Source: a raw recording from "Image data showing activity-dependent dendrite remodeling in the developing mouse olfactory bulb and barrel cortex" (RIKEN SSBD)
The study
Two-photon calcium imaging of the mouse olfactory bulb in the first postnatal week, when mitral cells prune their primary dendrites to a single glomerulus. The collection holds recordings without stimulus and odour trials in control and OSN-TeNT pups.

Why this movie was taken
It is one of several amyl acetate trials in postnatal day 6 OSN-TeNT pups, whose olfactory sensory neurons express tetanus toxin light chain, a blocker of transmitter release. GCaMP6f is in mitral/tufted cells (dendrites; glomerular layer inferred), imaged in vivo; wakefulness is not recorded. Odour was given for some tens of seconds, at unknown times and an unknown number of times, so no event can be assigned to it; the dilution is 1/1000 in the archive but 1 in 100 in the file name. Left: fluorescence (grey). Right: dF/F of the same field, black (0 or less) to pale yellow (0.3 or more), against a running 120 s median, so slow changes are suppressed. One plane, 509 x 509 µm; 465 frames 1.288 s apart, each the mean of 3 scans, 0 to 599 s. No motion or bleaching correction: movement and focus drift alter both panels; fine speckle is noise.

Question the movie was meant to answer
What calcium signals, if any, appear in mitral/tufted cells of this pup during the trial, and where and when?

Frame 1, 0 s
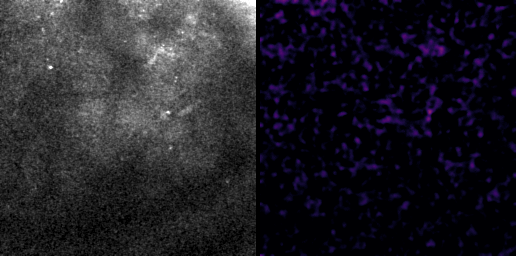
Mitral and tufted cells, the output neurons of this newborn olfactory bulb, send primary dendrites up to the glomeruli, where each branches into a tuft. There, sensory axons carrying one receptor type normally release glutamate onto the tufts, depolarizing them and letting calcium in, which GCaMP6f reports. At postnatal day 6 many mitral cells are still reducing several primary dendrites to one. In this pup tetanus toxin light chain should cleave VAMP2 in the sensory axon terminals, so odour may excite the nose yet pass little to the bulb. Neonatal mitral/tufted cells also generate activity themselves, through glutamate spilling from their own dendrites. In awake pups this activity travels across glomeruli as waves on days 1 to 2, but from about day 3 it becomes a patchwork in which single glomeruli light up separately, even with the nostril closed (PMC11873734). The trial therefore asks whether any calcium signals remain, and at this age the form to expect is a local, glomerulus-sized event rather than a wave.

At this moment the network looks quiet. Hazy, rounded patches of GCaMP6f fluorescence in the middle of the field are probably dendritic tufts in glomeruli, and a few brighter spots and short streaks may be individual processes or cells. The dF/F shows mostly scattered weak speckle; its slightly stronger clusters do not fill a glomerulus-sized territory, and one frame cannot separate them from noise or small movement. This serves as a provisional baseline.

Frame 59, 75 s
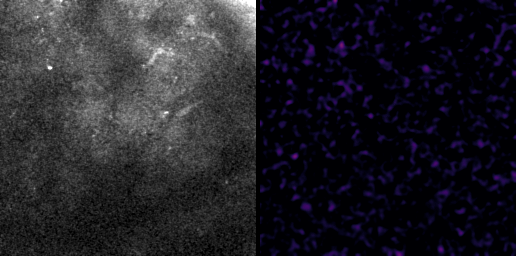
The mitral and tufted cells show no clear glomerular calcium event in these 75 s. The hazy, glomerulus-sized patches, probably pooled tufts, brighten by only 1 to 3%, and the weak dF/F clusters change place instead of returning to one tuft or process. The slightly stronger clusters at the start have not persisted, which fits noise or movement better than sustained activity. A point on the paired bright spots beside the central patches flashes for one frame at 10 s; calcium entering a very short stretch of dendrite or a small bright particle passing would look the same.

Mean fluorescence over the whole field has risen about 8%, proportionally most in dim tissue away from the tufts, so it is not a calcium rise of the tufts. A thin, curved process near the bright edge and a forked one below it have gradually become more distinct, while the middle of a short oblique process beside the central patches has dimmed. A slow focus drift would do this and could also add light to the whole field.

Quiet is what weak sensory drive would predict, but it does not show that the toxin worked: odour may not have been on, and neonatal bulb activity is often intermittent, with silent gaps.

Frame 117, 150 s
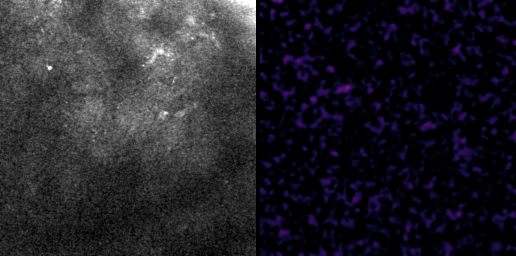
The mitral and tufted cells of one small territory now give a plausible local calcium signal. On the flank of the hazy tuft patch farthest from the bright edge, an area about 55 µm across, the size of a small glomerulus, brightens by roughly 5% for several seconds around 106 to 114 s, while the middle of that patch, the central tufts and the dim tissue beside it stay level. Tufts of one glomerulus depolarizing together would look like this, and such isolated events are the form that intrinsic activity takes at this age. At 150 s the same territory is not yet convincingly brighter again.

The curved process shows a different kind of signal: a point a few micrometres across flashes at 101 s for one frame. Calcium entering a short stretch of dendrite could do so, as could a small bright particle passing.

Fine processes keep changing gradually with the slow focus drift, the middle of the oblique one dimming and the paired bright spots strengthening; dendrite pruning would not remodel several of them together. Fluorescence across the field, including dim tissue, has risen about 4% further, so it does not point to the tufts. Between the local event and the flash, the rest of the field holds only shifting specks.

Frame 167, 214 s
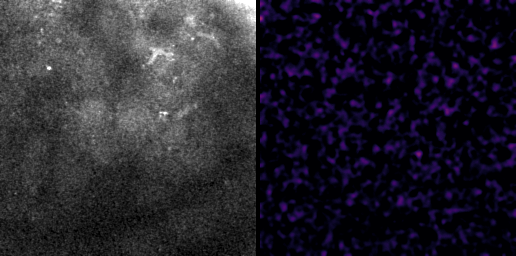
The mitral and tufted cells on the flank of the far tuft patch become active again, making this territory the best evidence for calcium signalling so far. It brightens by about 5% around 151 to 158 s and about 8% at 169 to 173 s, each time across roughly 55 µm and over several frames. At 170 to 172 s a thin process running into the patch brightens visibly in the fluorescence itself, by 20 to 25%, and has faded by 174 s. The neighbouring tufts do not join, and the patch does not shift sideways with the events. Tufts of one glomerulus, with a dendrite feeding them, could be firing together; a local focus or blood-vessel movement is the main alternative. From about 190 s to the end of this interval the territory is dimmer again.

A compact point on the curved process flashes at 174 s, reaching the top of the dF/F scale for one frame, at nearly the same place as at 101 s. A short dendritic calcium signal could return to one spot like this, although a passing particle cannot be excluded. A weaker one-frame spot at 192 s lies on a bright structure close by.

The fine processes drift slowly in appearance rather than sharpening and blurring by turns. Fluorescence continues its slow, field-wide rise.

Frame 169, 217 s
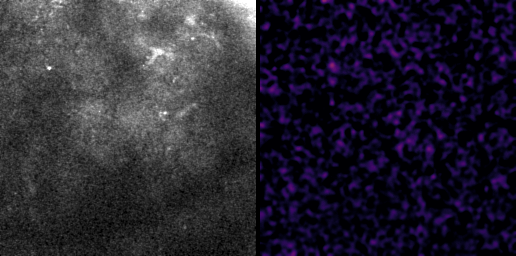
The mitral and tufted cells show no confined calcium event in these 3 s. At 217 s weak dF/F reaches its densest level so far, but it stays broken into specks, fills no glomerular territory and covers dim tissue away from the tufts. The regional fluorescence rises by 2 to 4% over the tufts and by up to 10% in the dimmest tissue. A weak shared depolarization could contribute, but the reach of the rise beyond the tufts favours a brightness change of the whole field. The territory that was active on the flank of the far patch takes no special part.

The strongest spot lies in hazy tissue above one tuft patch, with weaker specks below it. It was absent at 216 s and has no clear counterpart in the fluorescence. Calcium entry into a single process is possible, but one frame cannot show it, and a very brief GCaMP6f transient could largely decay before the next one. The tissue has not moved measurably sideways, so the slight change in the outline of the forked process is probably noise.

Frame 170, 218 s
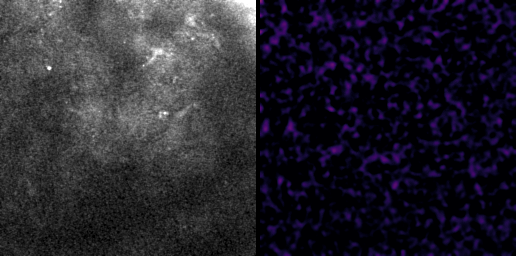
The mitral and tufted cells did not go on to a shared calcium event: a second later, dF/F over the central tuft patches is weaker and more broken, and its brighter specks lie in different places. A wave spreading among tufts, or a glomerular response, should have grown or at least held the same territory. Dim tissue stays about as bright, relative to its baseline, as a moment before or only slightly less, so what remains of the rise is not specific to the tufts.

The strong spot above one tuft patch has also faded to the level of the surrounding speckle. A GCaMP6f transient from one or a few spikes can largely decay within one 1.3 s frame, so a very brief signal in a single process is not excluded, only unsupported. The fine processes differ from the previous frame by no more than noise.

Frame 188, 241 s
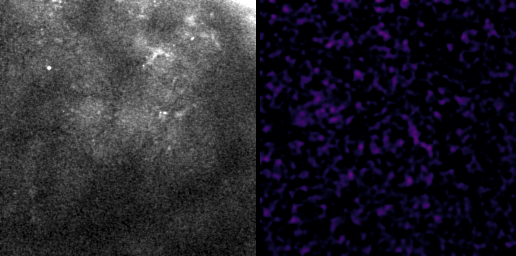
The mitral and tufted cells on the flank of the far tuft patch become active again after a quiet stretch. Until 238 s weak specks change place and this territory stays near its baseline. At 239 s it brightens by almost 9%, and it holds most of that rise through 240 and 241 s. The dF/F specks gather there into a loose patch at 241 s, partly over the dimmer tissue beside the hazy patch. This is the territory, roughly 55 µm across, that brightened around 110, 155 and 171 s.

Return to one place of glomerular size, for several frames, while the central tufts and the rest of the same patch stay level, makes noise unlikely. Tufts sharing one glomerulus could light up together like this through glutamate from their own dendrites, which the toxin in sensory axons should spare, or through residual sensory input. The tissue has not moved sideways, but a small local change of focus or of a blood vessel would be hard to tell apart.

A short dF/F streak below the oblique process appears only at 241 s and cannot be separated from noise.

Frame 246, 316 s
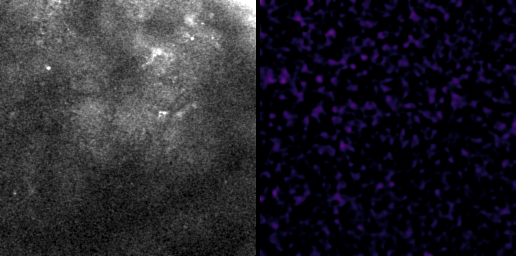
The mitral and tufted cells on the flank of the far tuft patch keep signalling intermittently. The rise seen at 241 s lasts until about 245 s and is gone by 248 s. The same territory then brightens by about 10% at 275 s, mostly in one frame, and again from about 310 to 315 s, building to about 10% at 313 s before falling away by 316 s. Such recurrence in one glomerulus-sized area supports local calcium entry over noise. The central tufts and the tissue on the other side stay level each time, so activity does not spread as a wave. Gaps of tens of seconds and slow, rather symmetrical rises do not look like single spikes; prolonged bursts in several tufts are possible, and local focus or vessel movement remains the alternative.

The forked process gives a weaker candidate. Two specks appear along its upper side at 292 s, and a small branched cluster, roughly 50 µm across, overlaps it at 303 s; both are gone at 316 s. Calcium entry into the dendrite could do this, but the pattern differs each time and does not return to one spot.

The slow focus drift is levelling off, and fluorescence of the whole field is about 18% above its start, dim tissue included.

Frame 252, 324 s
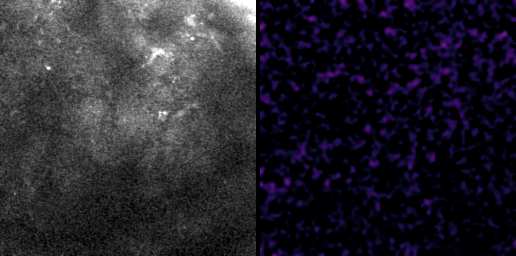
The mitral and tufted cells stay without a shared calcium event through 324 s, and the territory on the flank of the far patch, active until 315 s, has dropped to or below its baseline. Followed frame by frame, weak dF/F thins and thickens across the whole field, including dim tissue away from the tufts, which fits noise or a small brightness change better than a wave passing between dendrites.

A short cluster on the central tuft patch beside the paired bright spots at 318 s is gone a frame later, leaving a one-frame calcium signal unsupported. More interesting is a small cluster between the forked and curved processes, which builds from about 321 s and holds roughly the same place at 323 and 324 s. Calcium entry into a dendritic branch could persist like this. It remains weak, and neither the hazy tufts nor the nearby processes change beyond noise, so only further persistence or recurrence there would favour activity.

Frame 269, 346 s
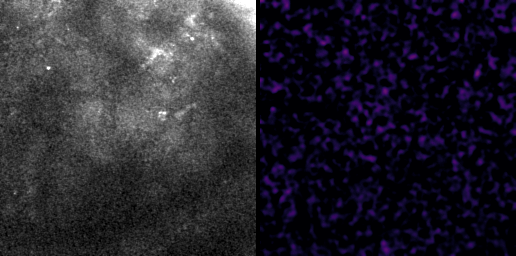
The mitral and tufted cells stay without a clear calcium event through 346 s. The cluster between the forked and curved processes, seen at 323 and 324 s, has dispersed by 328 s, and no matching cluster holds that place afterwards, so it gains no support as sustained activity in a dendritic branch. The territory on the flank of the far patch also stays at or below its baseline, so its events are separated by silent stretches of at least 30 s, as intermittent activity of one glomerulus would be.

A compact cluster appears at 332 s beside the forked process, near a few small bright spots, and is gone by 336 s. Brief calcium entry into one process could decay in that time, but noise would look the same.

At 346 s weak specks become denser over part of the central tuft patches, across roughly a glomerulus-sized area that was sparser at 342 s. Tufts of one glomerulus could be starting a weak shared signal, yet their fluorescence rises by only about 2%, no more than in the dimmest tissue; persistence over the same tufts would be needed to argue otherwise.

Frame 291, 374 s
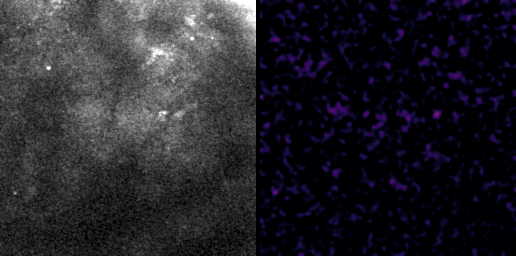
The mitral and tufted cells of the central patches did not sustain the possible signal of 346 s: by 351 s dF/F there is sparse again. A stronger speck just below the flank territory of the far patch, at 360 s, is gone by 365 s.

From about 371 s the flank territory itself becomes active again. It has brightened by about 6% at 374 s, and the small dF/F cluster on that patch marks it, in the place that was active around 110, 155, 171, 242, 275 and 313 s rather than where the 360 s speck lay. Tufts of one glomerulus drawing in calcium together would give this, and the level fluorescence of the central tufts argues against a wave joining them. The loose specks across the central patch are weaker and mark no filled territory.

The strongest spot at 374 s sits on the lower end of the oblique process. Brief calcium entry into that process is possible, but one frame cannot show it, and the process keeps its shape within noise. Another cluster lies around the isolated bright spot, outside the main tuft patches, and may be chance.

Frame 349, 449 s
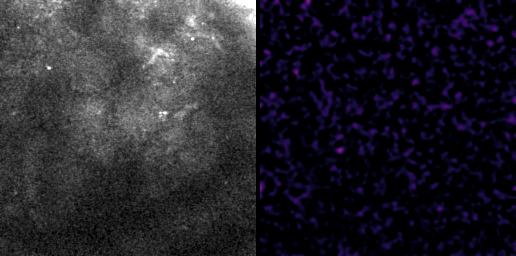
The mitral and tufted cells on the flank of the far patch carry on the rise seen at 374 s: the territory reaches almost 10% above baseline at 376 s, fills as a compact dF/F patch, and falls back by 378 s. A signal that grows over several frames in a place already active several times is hard to explain by noise, and fits tufts of one glomerulus firing together, with local tissue or vessel movement as the alternative. No strong event follows there through 449 s.

A compact point on the lower end of the oblique process flashes for one frame at 442 s, reaching the top of the dF/F scale. It is only about 7 µm across and clearly visible in the fluorescence, so it is not noise. Brief calcium entry into a short piece of dendrite could do this, as could a bright particle passing.

Denser dF/F at 399 s also covers dim tissue away from the tufts and has thinned by 412 s, unlike a wave confined to connected tufts. At 449 s the strongest speck lies below the far patch's flank, some 30 µm from the 360 s speck, so the two do not mark one recurring branch.

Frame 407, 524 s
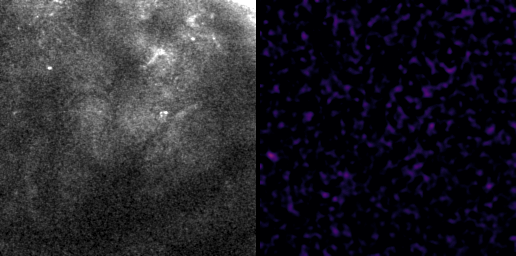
The mitral and tufted cells show brief, point-like signals on fine processes but no strong glomerular event through 524 s. At 462 s dF/F is denser across the whole field, dim tissue included, and two small clusters on the upper part of the far patch are gone by 474 s. The flank territory of that patch brightens only weakly at 473 to 474 s, within what chance can produce.

The curved process flashes at 474 s, at a point only a few micrometres across and for one frame, close to where it flashed at 101 and 174 s. A weaker spot at 487 s lies about 20 µm away on the same process. Repeated flashes on one structure favour a real event over noise: brief calcium entry into a stretch of dendrite, or bright particles passing if the structure is a vessel. The lower end of the oblique process flashes likewise at 518 s, near its 442 s flash. Neither process sharpens or blurs beyond noise at these moments, so a focus shift does not explain them.

At 524 s the strongest speck lies outside the tufts, as noise would.

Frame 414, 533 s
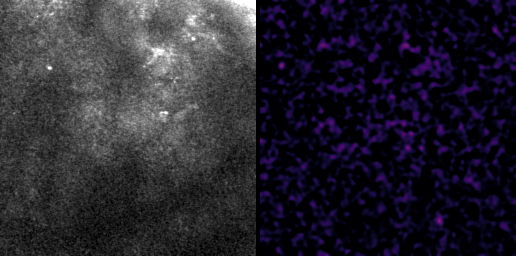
The mitral and tufted cells show no calcium event until 532 s, only weak specks that change place. Then, within one frame, dF/F at 533 s becomes denser than at any point since 524 s. It gathers in a patch roughly 70 µm across beside the forked process, near the size of a glomerulus, and more loosely over the central tuft patch below. Tufts depolarizing together, through glutamate from their own dendrites or residual sensory input, could begin this way.

The rise also covers dim tissue away from the tufts, however, and one of its stronger spots lies there. Fluorescence over the central tufts and over dim tissue rises alike, by about 4%, so a field-wide brightness change could explain much of it. The territory on the flank of the far patch, so far the most active place, does not take part. The patch beside the forked process remains a candidate, and continued signal there as the background thins would favour calcium entry.

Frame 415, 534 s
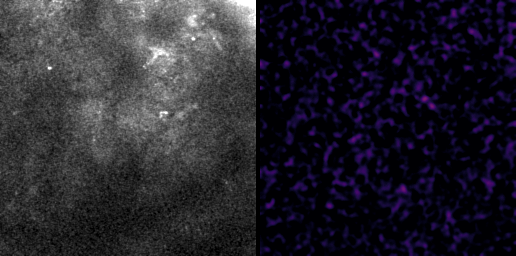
The mitral and tufted cells did not carry the 533 s rise into a glomerular or shared event: one frame later, the patch beside the forked process has broken into scattered specks and dF/F over the central tufts has thinned. A very brief signal could decay that fast, but a wave recruiting connected tufts should have held or spread. Dim tissue stays a few per cent brighter while the central tufts fall back, so noise or a brightness change of the field is now the likelier reading.

The strongest signal is now a pair of adjoining spots, about 20 µm apart, in hazy tissue between the forked process and the paired bright spots. A weaker speck lay close to the upper one at 533 s, so calcium entry into a short dendritic stretch is possible. No matching process brightens there, though, so one weak frame leaves it unsupported.

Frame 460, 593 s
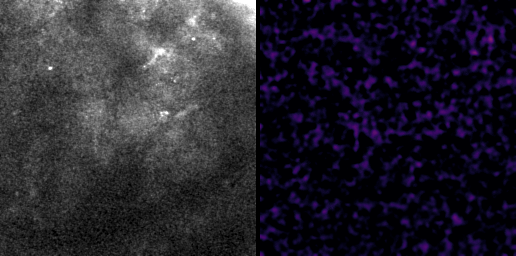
The mitral and tufted cells on the flank of the far patch become active once more. The territory brightens by about 7% over 541 to 546 s, and the cluster seen at 545 s lies on it, at the same flank that was active around 375 s and earlier; it has faded by 554 s. Recurrence in one area of glomerular size, with the central tufts level, supports bursts in the tufts of one glomerulus. Single specks at 573 and 584 s do not form such an event.

The curved process flashes again for one frame at 553 s, at a compact point, as it did at 101, 174 and 474 s.

At 593 s dF/F is denser across much of the field, with tufts up by 2 to 5% and dim tissue by about 1%. A weak shared signal is possible, but one frame cannot show it. A thin process in the lower far patch stands out at the same moment more than at any other time in this trial so far. Brief calcium entry into that dendrite is a fair candidate, because the other fine processes do not change beyond noise.

Activity is therefore sparse and local, which intrinsic firing without sensory drive could produce, but without odour timing it cannot show that the toxin abolished a response.

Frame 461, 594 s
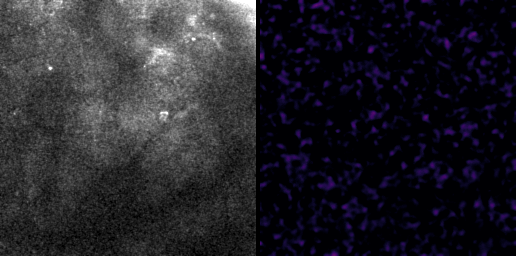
The mitral and tufted cells did not carry the 593 s density into a calcium event. One frame later dF/F over the central tuft patches is sparser and fluorescence over the tufts has fallen below its local baseline, while weak specks remain over dim tissue on either side and below. Activity spreading between connected tufts would be expected to hold or grow there, so noise or a brightness change of the whole field gains support as the explanation.

The streak on the thin process in the far patch has gone from dF/F, and the process itself is back to its usual faintness. A brief calcium transient could decay that fast; the other fine processes differ from the frame before by no more than noise, so a focus shift is not needed, but a single frame leaves the dendrite a candidate only. The flank territory of the far patch is quiet. One of the stronger remaining specks lies on the paired bright spots, and another, between the far and central patches, has no clear counterpart in the fluorescence.

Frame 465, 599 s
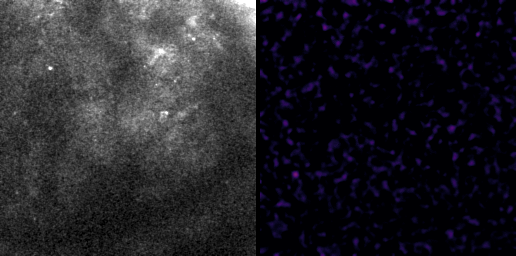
The mitral and tufted cells end the trial quietly. Weak dF/F becomes denser at 596 s, but across tufts and dim tissue alike, and has thinned again by 599 s, as noise or a field-wide brightness change would do and a wave between connected tufts would not. One of the stronger spots at 598 s lies on the paired bright spots and is gone a frame later. The strongest at 599 s lies in dim tissue outside the tufts.

Over the whole 599 s one place stands out. A territory about 55 µm across, on the flank of the far patch, brightened by some 4 to 8% on eight occasions between 106 and 546 s, each lasting about 4 to 8 s, while neighbouring tufts stayed level. Local bursts in one glomerulus fit the patchwork activity described at this age in awake pups (PMC11873734), and toxin in sensory axons should spare them; local focus or vessel movement is not ruled out. The curved and oblique processes added single-frame flashes. No wave or shared event appeared. Without odour timing or a control pup, this one plane cannot tell odour responses from spontaneous activity, or separate toxin action from ordinary sparseness.

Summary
Mitral and tufted cells receive glutamate from sensory axons in glomeruli and also excite one another through dendritic glutamate. In other work on awake pups the intrinsic activity travels as waves on days 1 to 2 and becomes glomerulus-specific from about day 3 (PMC11873734). In this pup, tetanus toxin should leave mainly that intrinsic source. Most of the field stayed quiet, but one territory about 55 µm across, on the flank of the tuft patch farthest from the bright edge, brightened again and again: around 106 to 114, 151 to 158, 169 to 173, 239 to 245, 275, 310 to 315, 371 to 377 and 541 to 546 s. Each rise averaged 4 to 8%. At 170 to 172 s a thin process entering the patch brightened by 20 to 25%. The curved process flashed at a point for single frames at 101, 174, 474 and 553 s, and the lower end of the oblique process at 442 and 518 s. Denser dF/F at 217, 462 and 533 s also covered dim tissue and so does not show shared activity. Fluorescence of the whole field rose about 18% over the first five minutes as focus drifted slowly; the processes' frame-to-frame changes in sharpness were no more than noise.

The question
The movie answers the question partly. It shows a weak, local, recurring signal in one glomerulus-sized territory, and no wave or shared event. Noise is unlikely to explain it: comparable areas elsewhere gave at most two such events and usually none, the place was the same in both halves of the trial, and neither sideways movement nor the brightness of the whole field followed it. Calcium entry into the tufts of one glomerulus is the best reading, but small local focus or vessel movement remains possible, because the rises are slow and nearly symmetrical. The flashes on fine processes are real brightenings of uncertain cause. Slow shared changes are suppressed in dF/F, and the slow rise in fluorescence, which includes dim tissue, cannot be read as calcium. Without odour timing or a control pup, neither the activity nor the quiet can be assigned to the odour or the toxin.

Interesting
1. The territory on the flank of the far patch was active eight times at irregular gaps of about 15 to 165 s, while adjoining tufts were level. Isolated glomerular bursts of this kind are what intrinsic activity would look like at this age with sensory release blocked. I am confident that the recurrence is real and fairly sure it is calcium. A calcium-independent red label, volumetric imaging and blocking glutamate receptors would test it.

2. The curved and oblique processes flashed at points of about 5 to 7 µm for one 1.3 s frame, the strongest at 174 and 442 s. These could be brief calcium signals in a short stretch of dendrite, which would matter if local activity guides pruning, or bright particles moving through small vessels. My confidence in either is low. Faster scanning and a vessel dye would separate them.

3. No wave crossed the field in ten minutes. Waves would be expected at days 1 to 2 rather than day 6, so this needs no failure of the bulb; anaesthesia or weak indicator signal could also contribute. Longer recordings with wakefulness monitored, and a glutamate challenge at the end to prove that GCaMP6f can respond, would test it.

